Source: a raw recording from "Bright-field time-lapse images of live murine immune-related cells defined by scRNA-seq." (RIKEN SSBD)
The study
The depositors filmed single live mouse cells in bright field, then isolated each with an automated cell picker and profiled it by single-cell RNA sequencing, which gave its type. One set covers three cell lines; the other covers primary peripheral blood mononuclear cells (CD4+ T, CD8+ T and B cells).

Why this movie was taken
It is one of many in the blood-cell collection, made to pair live images with sequencing-defined type; it was not chosen for any event. It shows one primary CD8+ T cell. Greyscale transmitted light, Nikon Ti2-E inverted microscope, 20x objective, one focal plane; brightness is optical contrast and depends on focus, not a reporter. 30 frames, 1 min apart, 0 to 29 min; no frames dropped or averaged. The field is 32 x 32 µm, enlarged 4x (bicubic) from 0.32 to 0.08 µm per pixel, so fine detail is limited; contrast is fixed. The crop appears re-centred on the cell in each frame (inferred), so travel cannot be read. Any other cell in view is of unknown type. No treatment, stimulus or control is recorded; medium, temperature and substrate are unknown.

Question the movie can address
What do the cell's outline, size and internal texture look like over 29 min, and do they change?

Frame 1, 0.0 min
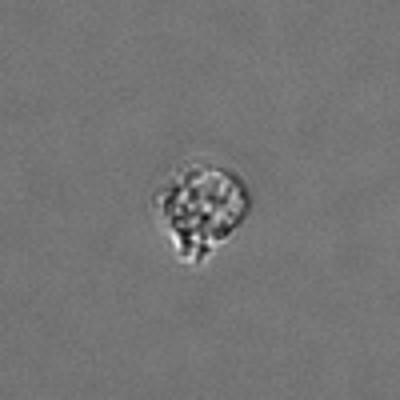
This CD8+ T cell is polarised rather than a resting sphere: a rounded body about 6-7 µm across narrows at one side into a stubby projection about 2 µm long. In mouse T cells of this size, the nucleus fills most of the cell, leaving a thin rim of cytoplasm, with mitochondria and other organelles often gathered on one side. Beneath the membrane, an actomyosin cortex sets the shape. From other work, evenly distributed tension keeps a circulating lymphocyte round, whereas polarised contraction and actin assembly make a protrusive front and a narrow rear, the uropod, as it crawls in search of antigen.

The projection could be a uropod, a small protrusion or a bleb; one frame cannot decide, since neither direction of travel nor turnover is visible. An attached fragment is also possible. The rest of the outline is smooth on the side away from it and more uneven nearby, which fits a locally active or deformed cortex. The coarse interior mottling probably mixes chromatin, organelles and focus-dependent contrast, so no nuclear border can be assigned.

With no recorded stimulus, the movie tests baseline behaviour: whether this asymmetry persists, as in stable polarity, or is remodelled over minutes, and whether the cell keeps its size and texture.

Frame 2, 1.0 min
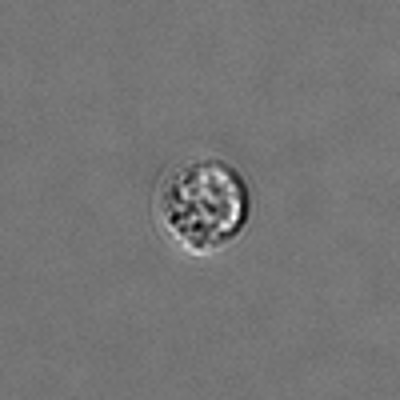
The T cell has rounded up within a minute: the stubby projection is gone, leaving a nearly circular outline about 7-8 µm across with only a slight taper where it stood. The likeliest cause is that the cortex drew the projection back in. In other cells, a bleb forms where membrane lifts off the cortex, expands for 10-30 s, and is then retracted over 1-2 min as a new actin cortex forms beneath it and probably contracts through myosin [PMC4632591]. A short-lived actin protrusion could collapse as quickly. Reabsorbing so small a volume would barely widen the body.

The cell may instead have rolled, turning the projection along the optical axis. A shed fragment is less likely, as none lies nearby, though it could have drifted away. So brief a projection does not yet behave like a settled uropod.

The coarsest internal texture still lies toward the former projection, perhaps marking organelle-rich cytoplasm, but the stronger opposite rim suggests that focus or tilt also changed.

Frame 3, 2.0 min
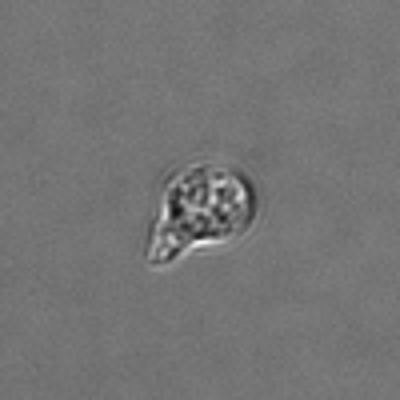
The T cell is asymmetric again: a tapering projection about 3 µm long, longer than the first, extends from a body still about 7 µm across. It stands on roughly the side where the earlier one disappeared, so this side is probably a persistent weak or active region of the cortex, or the same structure has swung back into view after the cell rolled or tilted.

The shape argues against a simple bleb. Young blebs are typically round and clear, whereas this extension is conical with a blunt end, has mottled contents, and joins the body through a concave flank. That fits cytoplasm, perhaps with organelles, squeezed into a uropod-like rear by actomyosin contraction, though an actin-driven protrusion remains possible without a travel direction.

Shedding of the first projection now looks less likely, since a projection has returned to its side. The cell is now about 10 µm long overall and its projected area is roughly a sixth larger than a minute ago, because the tail lies beside the body in view; the body need lose only a few percent of its volume to fill it.

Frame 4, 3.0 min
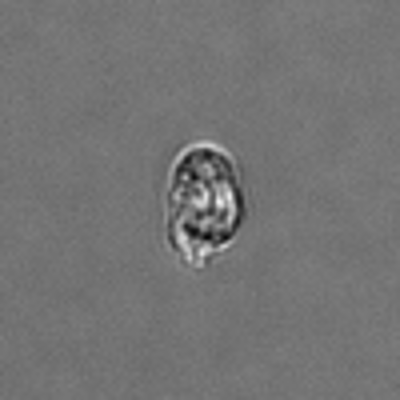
The T cell has changed the shape of its whole body, not just its tail. The round body of about 7 µm is now an oval roughly 6 by 8.5 µm, lengthened along the axis of the projection, which has shrunk to a narrow, ragged tip of about 1-1.5 µm. Projected area stays similar, so the cell has probably redistributed its contents rather than swollen or shrunk. Because the nucleus fills most of such a cell, it has probably been deformed too.

A smooth, broad end opposite a small tail resembles a crawling lymphocyte, in which the cortex squeezes the flanks and draws the rear toward the body. That strengthens the uropod reading, though without a travel direction it remains a guess. Rolling alone explains this less well, unless the body was already oval and seen end-on; the axis has swung by some 40°, so some turning is likely. The tip's split look may be folded membrane, or focus.

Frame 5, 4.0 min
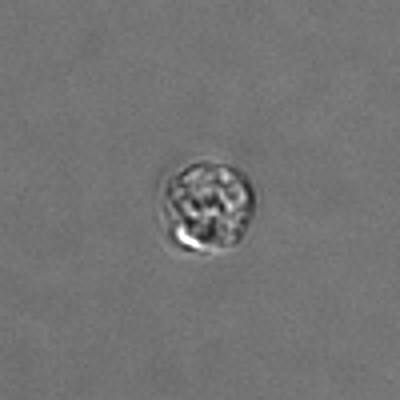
The T cell has rounded up again: within a minute it has gone from an oval with a ragged tail to a nearly circular body about 7-7.5 µm across with no visible projection. Probably polarised contraction relaxed and cortical tension evened out around the cell, letting the nucleus and cytoplasm spring back. Turning alone explains this less well, because the 6 by 8.5 µm oval seen end-on should give a disc nearer 6 µm, unless it was also wide in depth.

A strongly refractile crescent lies just inside the edge near the former tail. It may be the retracted projection folded against the body or cytoplasm gathered there, though a tilted edge acting as a lens could look similar.

This second rounding weakens the stable-uropod reading: the cell seems to polarise briefly and repeatedly, perhaps for want of firm adhesion. Sampling once a minute cannot show whether this has a rhythm. Projected area falls by roughly 10-15%, back to its level at 1 min, which a cell becoming taller as it rounds could produce without losing volume; there is no sign of swelling.

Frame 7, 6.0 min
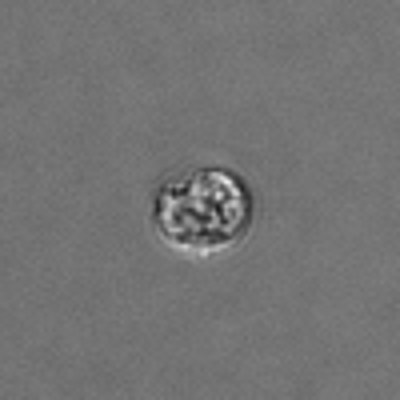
The T cell has broken its symmetry again, this time with a broad lobe instead of a narrow tail. A low shoulder swelled from one flank by 5 min, on the half of the cell that carried the earlier projections. By 6 min a notch about 1 µm deep sets this lobe, some 3 µm across, apart from the smooth, rounded main body, and the cell is about 8 µm wide.

Cortical tension has probably become uneven: a weaker or actin-building region lets cytoplasm out while actomyosin tightens beside it. The lobe's mottled contents argue against a young, clear bleb. The notch is on one side only, so it need not be a ring, and nothing here indicates division. A tail folded against the body and seen obliquely could also produce it.

The refractile crescent faded within a minute, so it was not a lasting structure; the tail may have unfolded, or the cell tilted. The round state was equally brief, which supports continual remodelling over a settled uropod.

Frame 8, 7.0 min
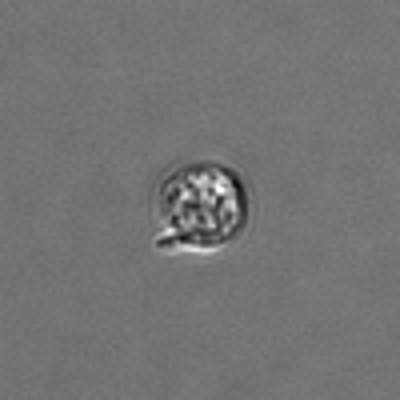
The T cell has drawn its broad lobe back within a minute and now carries a thin tail instead. The notch has filled out, leaving a rounded body about 7 µm across, and a straight, tapered projection about 2 µm long leaves the edge almost at a tangent, on the same half as the earlier projections.

Cortical contraction has probably pushed the lobe's contents back into the body, leaving a narrow remnant of membrane and cortex. A new actin-supported protrusion, or a tail previously folded against the cell and now swung into profile, would look similar. The projection is too thin and straight for a typical bleb. It could be a retraction fibre, but no attachment at its tip can be seen.

Between this tail and the former notch, the margin is smoother and paler than the mottled interior. It may be organelle-poor cytoplasm, as in a shallow bleb or thin lamella, though tilt could also thin its contrast. The repeated return of projections to this half supports a persistent axis with a changeable shape.

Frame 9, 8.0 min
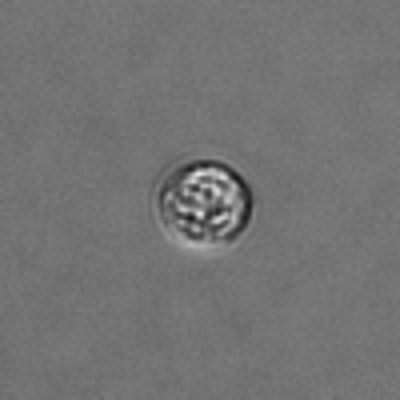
The T cell has returned to a near-circle for the third time, after the similar states at 1 and 4 min. The thin tail is gone within a minute and the body is about 7.5 µm across, with no projection in profile. Cortical tension has probably evened out again, with the remnant of membrane and cortex drawn in. So slender a tail holds well under 1% of the cell's volume, so absorbing it would not measurably swell the body. If it was a retraction fibre, it has let go, but no tip attachment was ever seen. No detached fragment is visible.

The internal mottling has rearranged throughout, more than tail retraction alone would require, so the cell may also have rolled and hidden the tail along the optical axis, or focus shifted. A smoother, paler margin lies near the former tail. The edge has been palest on this side in nearly every frame so far, whatever the outline, so a fixed tilt or uneven lighting explains it better than organelle-poor cytoplasm beside an off-centre nucleus.

Repeated rounding favours short-lived polarisation over a settled uropod.

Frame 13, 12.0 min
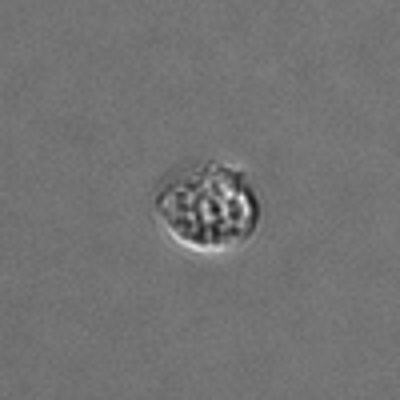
The T cell is deforming at more than one site at once, which a single contracted rear does not readily explain. Its round outline roughened along one side by 9 min, became angular by 10 min, and was oval with a blunt corner by 11 min. At 12 min the cell is about 8.4 µm wide, with a pointed end and, roughly a quarter-turn away, a ragged outgrowth about 1-1.5 µm high; the flank between them is flattened, while the opposite margin stays smooth.

Probably the cortex is building actin or weakening at several nearby spots while myosin tension holds the smooth side. The outgrowth's uneven, textured edge looks more like ruffles or folded membrane than a clear, round bleb, though the resolution cannot settle this. Rolling may add to the shifting corners and mottling, but cannot by itself turn a smooth sphere ragged.

The single persistent axis I favoured earlier now looks too simple: a broader active sector fits better. Projected area shows no clear change, so there is no sign of swelling.

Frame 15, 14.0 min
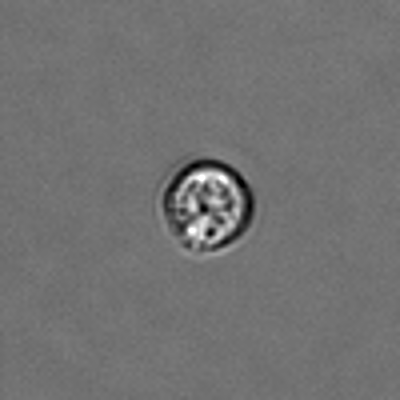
The T cell has rounded up for a fourth time, and its ragged membrane has smoothed out. By 13 min the pointed end and outgrowth had been absorbed into a round body with a finely uneven margin and one small step on another flank; by 14 min the outline is smooth and about 7.5 µm across. The order suggests that the cortex first pulled in the large protrusions, then evened out the small folds, probably as tension rose all around the cell.

A dark rim now surrounds a bright interior, a change across almost the whole cell within one minute. A taller, rounder cell would act as a stronger lens, but a cell lifting off the substrate or drifting through focus would look similar, so the sharper mottling and dark spots need not be new organelles.

The rim is interrupted at one slightly bulging spot, on the side that was smooth at 12 min. The edge has been palest on this side for most of the movie, so the gap need not mark local cortical activity; only the slight bulge might. With no clear swelling and a recovered outline, membrane rupture is unlikely; early apoptotic blebbing is not excluded.

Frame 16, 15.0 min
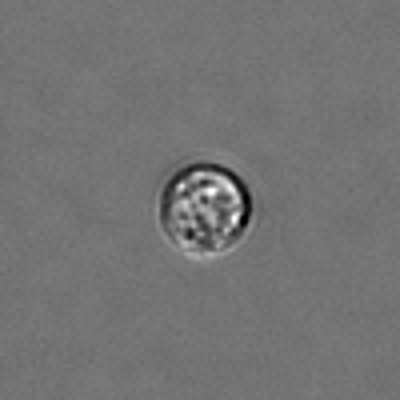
The T cell has stayed round, at about 7.5 µm across, for longer than in its earlier rounded states, which had each given way by the next minute. Cortical tension is probably still even enough all around to hold back new protrusions. The slight bulge at 14 min has settled into the outline instead of growing, so that spot was probably a minor unevenness in the cortex or a tilted edge, not the start of a bleb. The unchanged size and absence of new blebs weaken the apoptosis alternative, though one minute cannot rule it out.

The interior has not stayed still: the prominent dark spots no longer match in position, and the gap in the dark rim has widened into a broad arc on the same side. The cell may have rolled or tilted, which a loosely attached sphere does easily, while organelles may also have moved. A focus shift could change both rim and mottling, so individual spots cannot be tracked as organelles.

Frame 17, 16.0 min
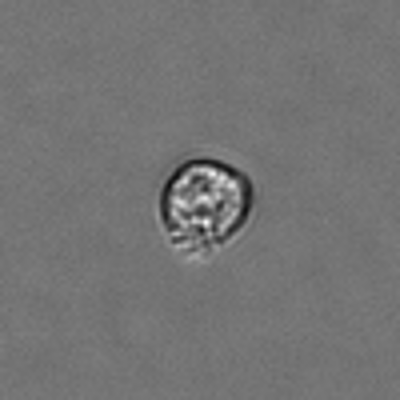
The T cell has broken its symmetry after about two minutes as a sphere. It now tapers slightly to a frayed end about 4 µm wide, where short bands replace the dark rim, and a blunt corner has appeared on the far flank. Probably the cortex there has weakened or begun building actin, throwing the membrane into ruffles or folds, while even tension keeps most of the remaining outline smooth. A tail folded beneath the cell could give similar bands. A uniform focus shift is unlikely, because the rim stays strong elsewhere, but tilt could contribute.

The frayed end lies where the rim was already interrupted. That gap is weak evidence of an early start there, because the edge has been palest on this side for most of the movie, including while it was smooth and the opposite side was ragged; the new taper and bands are what mark activity. No clear, rounded blebs are visible and the body stays about 7.5 µm across, which favours reversible remodelling over apoptotic blebbing without excluding it.

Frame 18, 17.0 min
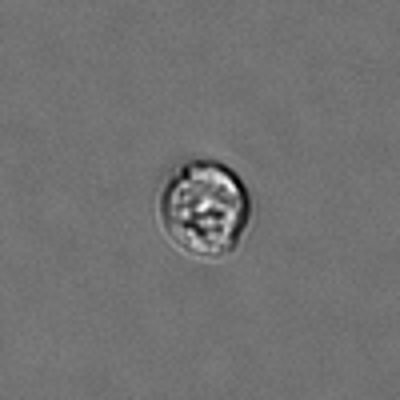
The T cell has replaced its frayed end with a smooth, broad cap within a minute, while a small step with a dark spot, well under 1 µm deep, has appeared at the opposite end. Probably cytoplasm has pushed into the ruffled region and pulled its folds taut; folds drawn in by rising cortical tension would look similar. The cap meets the body through a slight dip on one flank, which may mark the border between a slack and a tighter stretch of cortex.

The cap's rounded outline and flanking dip recall a shallow bleb, but its mottled contents argue against a clear, young one. Its thin, pale edge adds little, because the edge on this side has been the palest through most earlier changes of shape. The new step may be a membrane fold or local contraction, and again places activity outside a single sector.

The blunt corner has gone, and the cell is about 7 by 8 µm. With no fragments or swelling, reversible remodelling remains the likelier reading, though early apoptosis stays possible.

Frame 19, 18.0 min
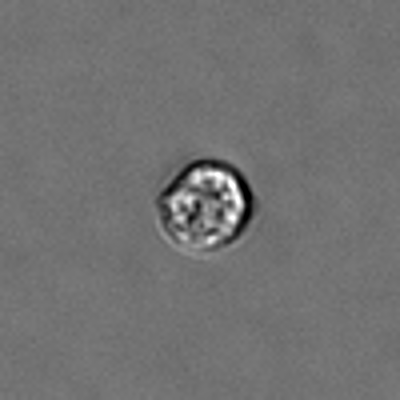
The T cell has absorbed its broad cap into a rounder body about 7.5 µm across, while one flank has straightened over about 3 µm and now ends in a small, blunt point; the margin across from that point is also slightly angular. The cortex has probably evened out where the dip marked the cap's border, letting cytoplasm flow back. The step and its dark spot are gone from the straightened flank, so a membrane fold there may have been pulled taut. The point could be a new actin-supported protrusion, a displaced remnant of that fold, or a tiny tail turned into profile; no attachment at its tip is visible. It recalls the point and flattened flank at 12 min, so the cell may be revisiting a similar deformation.

The pale edge remains although the cap has lost its shape, so it does not mark the cap itself; fixed tilt or uneven lighting explains it better. The interior mottling has rearranged again, which fits some rolling or a focus change. With no fragments, swelling or distinct rounded blebs, reversible remodelling is still favoured.

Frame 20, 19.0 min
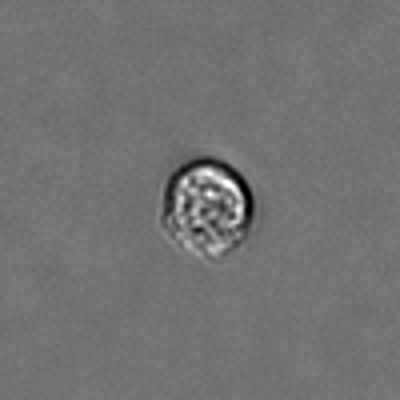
The T cell has extended one side into a blunt wedge while the straightened flank next to it rounded out. The cell is now about 7 by 8.3 µm, with little change in projected area, so it has probably moved contents toward the wedge rather than swollen. One possibility is that the cortex holds the smooth half under even tension while a weaker or actin-building sector yields. The wedge's straight sides and mottled, streaked contents fit folded membrane or organelle-bearing cytoplasm better than a round, clear bleb.

The small point has shrunk to a low shoulder where the dark rim stops, perhaps marking the border between the two stretches of cortex, although turning could have shifted it. The wedge forms on the pale-edged side, but that side has looked pale in round and deformed states alike, so its outline, not its paleness, shows that the cortex yielded. This resembles the frayed end at 16 min, so the same sector may be reactivating, but rolling prevents certainty.

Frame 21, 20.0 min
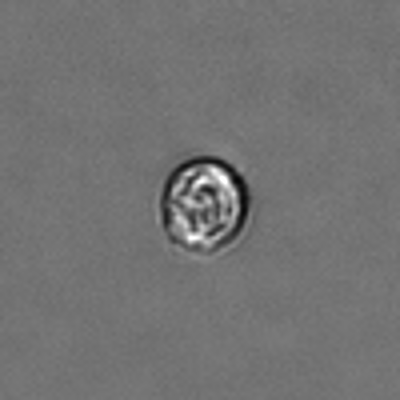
The T cell has drawn its blunt wedge in within a minute and become a compact oval, about 7 by 7.8 µm. Cortical tension has probably risen or evened out along the yielding sector, pushing its contents back into the body. Projected area looks slightly smaller, which a cell rounding up in depth would produce without losing volume; measurement error is comparable.

The dark rim now runs almost all the way round, thinning only at the former wedge, where a small corner and slight unevenness remain. These may be the last folds being absorbed. The wedge could instead have rolled beneath the body: the fine mottling has given way to coarse, curved bands, a change so widespread that turning or focus probably contributes, so the bands cannot be called chromatin or organelles.

A smoother patch inside the edge beside that corner may be organelle-poor cytoplasm. With no distinct blebs or fragments, another reversible cycle of deformation and recovery is the likeliest reading.

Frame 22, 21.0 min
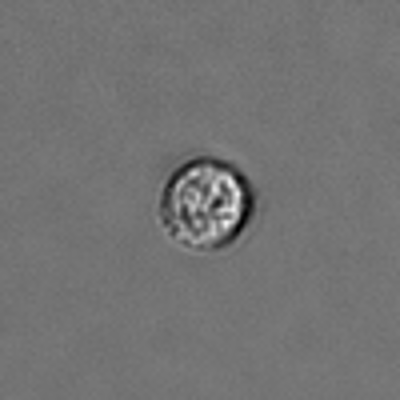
The T cell has finished rounding up: the compact oval has become a near-circle about 7.4 µm across, with almost the same projected area, so its contents have probably been redistributed without swelling or loss. Cortical tension has probably evened out further, absorbing the corner left by the wedge. A turn that brought an oval end-on would more likely have reduced the area.

The recovery is incomplete. On the former wedge's side, small dark beads well under 1 µm across now break up the rim, and the smoother patch can no longer be recognised. These may be residual membrane folds, or small ruffles beginning there as at 16 min. The patch therefore gives little support to a lasting organelle-poor zone.

The curved bands inside have broken into finer mottling within a minute, which suggests that they were largely a product of tilt or focus. The opposite rim is thicker, so some tilt is likely. No rounded blebs or fragments appear, in keeping with reversible remodelling.

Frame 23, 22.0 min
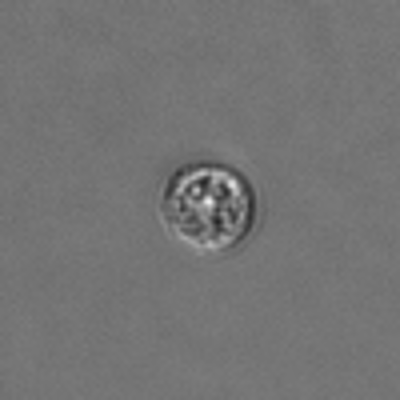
The T cell has held its rounded state for a second minute, still about 7.5 µm across, so cortical tension is probably even enough to prevent another protrusion. The dark beads on the former wedge's side have gone, leaving a smoother, pale edge. They did not grow into a frayed end as at 16 min, which favours residual membrane folds being absorbed over new ruffles, though blurring could also hide them. That flank is slightly flattened and a faint corner lies farther round the rim, so the cortex may not be fully uniform.

The dark rim has weakened all round, including on the side where it was thickest. The cell may have become slightly flatter and so a weaker lens, but a small focus shift explains this at least as well. The interior now shows separate dark patches around a bright central spot; turning or focus could produce these, so they cannot be called new organelles or condensed chromatin. With no blebs, fragments or swelling, reversible remodelling remains favoured.

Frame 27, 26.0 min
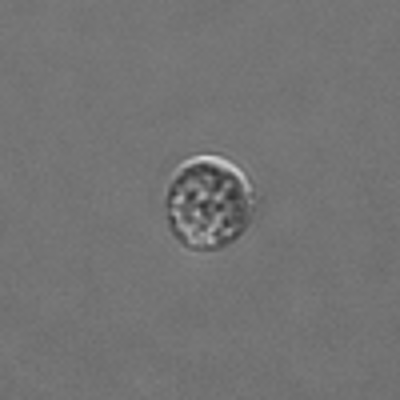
The T cell has gone through another cycle of deformation and recovery. A small step broke one flank by 23 min, and by 24 min the cell tapered to a frayed end with a fold-like band beside it. By 25 min it was a smooth oval, and now it is rounder, about 7 by 7.8 µm. Probably a slack or actin-building stretch of cortex threw the membrane into ruffles or folds, then rising tension drew them in. The taper and band are the firmer signs of this: contrast has been the weakest of the movie since 22 min, so part of the fraying may be an edge passing through focus.

A thin, bright crescent without mottling now caps the opposite, formerly dark-rimmed side, while the interior has turned darker than its surroundings. The cell's contrast has reversed rather than gained a new zone: the brightest side of the edge, which had faced one way for most of the movie, has switched to the other. A change in the cell's height relative to focus explains that better than organelle-poor cytoplasm in a shallow bleb or thin lamella. Without swelling, fragments or distinct round blebs, reversible remodelling remains favoured; early apoptosis is not excluded.

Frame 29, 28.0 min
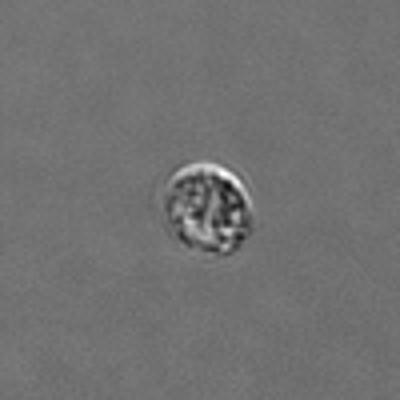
The T cell has pushed out another small outgrowth and largely drawn it back. By 27 min a blunt, banded corner about 2 µm wide and less than 1 µm high stood just beyond one end of the bright crescent, below a shallow notch; now only an uneven, slightly tapered edge with dark beads remains there. Cortical tension probably dipped locally, or actin assembled, throwing membrane into folds that contraction then pulled in. The bands argue against a clear, round bleb, though a tail swinging through profile could look similar.

The crescent has lasted since 26 min and looks thicker, but it lies on the side that carried the dark rim, and the interior stays dark as the rim brightens. That pattern fits a lasting shift of the cell relative to focus, with some tilt, better than an organelle-poor margin beside a displaced nucleus. For the same reason, the coarser, darker interior gives no ground for inferring chromatin condensation.

The cell remains about 7 by 8 µm, without fragments or swelling, which favours continued reversible remodelling over apoptosis.

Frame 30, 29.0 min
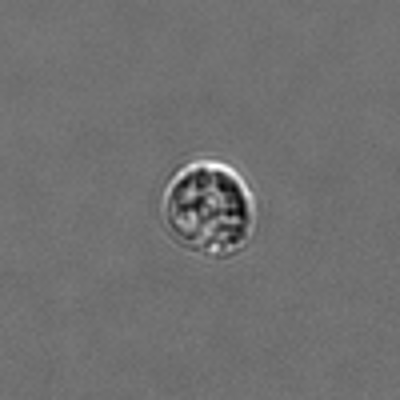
The T cell ends the movie rounded again: the tapered, beaded edge has smoothed into a low bulge, leaving a body about 7.5 by 8 µm. Cortical tension has probably absorbed the remaining folds, though recovery is incomplete, as bright spots inside the bulge may be trapped folds or organelles.

The bright crescent now continues, more thinly, around most of the cell. An organelle-poor margin beside a displaced nucleus should stay on one side, so this spread strengthens the case for a shift relative to focus, with some tilt. The same shift would broaden the apparent edge and coarsen the interior, so neither swelling nor chromatin condensation can be inferred.

Over 29 min, the cell has repeatedly deformed and recovered within minutes, without clear lasting size change or visible fragments. That fits a live, unsettled cortex better than a stable uropod or progressive apoptosis, though rolling may contribute and later death is not excluded.

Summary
A T cell's shape reflects a balance between cortical actomyosin tension, which rounds it, and local actin assembly or cortical weakening, which lets membrane and cytoplasm out. This CD8+ T cell repeatedly shifted between the two. It began with a stubby projection (0 min), rounded up (1 min), extended a conical tail about 3 µm long (2 min), elongated to an oval (3 min) and rounded again (4 min). A notched lobe (6 min) gave way to a thin tail (7 min), then a near-circle (8 min). After ragged deformation at two sites (12 min), it stayed round at 14-15 min. Smaller frayed ends, caps and wedges followed (16-19 min), then another rounded spell (21-22 min). Further small outgrowths at 24 and 27 min were largely absorbed by 29 min. The cell probably redistributed its contents without changing volume. No division, fragmentation or settled uropod was seen. The forces are inferred, and rolling may have contributed to some changes.

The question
Partly answered. The outline clearly changes: projections or folds alternate with near-circles, often between consecutive frames (0-4, 6-8, 12-14, 16-22 and 24-29 min). Size shows no clear lasting change: the body stays mostly about 7-8 µm across, and projected area is similar at the start and end (about 48 and 50 µm²). Area rises by about a sixth at 2-3 min, when the cell with its tail is about 10 µm long and the body alone reaches about 8.5 µm, then falls back by 4 min. Depth is not seen, so constant volume is not proven. Internal texture changes almost completely from minute to minute, and in-plane turning does not restore a match. Much of the slower change is probably optical: the interior becomes bright within a dark rim at 14 min, contrast fades at 22-25 min, then reverses to a dark interior with a bright edge by 26-29 min, as expected if the cell shifts relative to focus. One focal plane cannot separate organelle or chromatin movement from rolling, tilt or focus. The movie cannot show the cause, or whether CD8+ T cells differ from other types.

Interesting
1. The cell's projections were longest early (2-3 µm by 7 min) and generally smaller later, while near-circular states lasted longer (14-15, 21-22 min). The cell may be settling after handling, losing adhesion or slowing metabolically. Low confidence, from one cell. Such restlessness is not universal: one other CD8+ cell in the collection (plate 4, cell 58) stayed almost circular for 29 min, with an axis ratio below 1.1 against up to about 1.6 here. Longer imaging at controlled temperature, on ICAM-1 versus a non-adhesive surface, with a viability dye, would test this.

2. Outgrowths often returned to the same half, while much of the opposite margin stayed smooth. The cell may keep a polarity axis without a stable uropod, perhaps linked to its centrosome or ERM proteins, which gather at the uropod of migrating T cells [PMC3826749]. Low confidence: 9-12 min and parts of 16-18 min were exceptions, and the pale edge on that half faced the same way in nearly every frame to 24 min, so it reflects tilt or lighting and cannot mark the active cortex. Three-dimensional imaging of a membrane, actin and centrosome label would test it.

3. Deformations were usually reversed within one to three minutes, suggesting rapid cortical repair or contraction. Moderate confidence in the reversals, low in the mechanism. In other cells a bleb expands in 10-30 s and retracts over 1-2 min [PMC4632591], so one frame a minute can miss a bleb's clear, round stage. Imaging every few seconds with labelled actin and myosin, with and without a ROCK inhibitor, would help separate blebs, ruffles and rolling. Arp2/3 inhibition needs care, because partial Arp2/3 loss itself makes T cells bleb [PMC7028084]. Annexin V would check for early apoptosis.

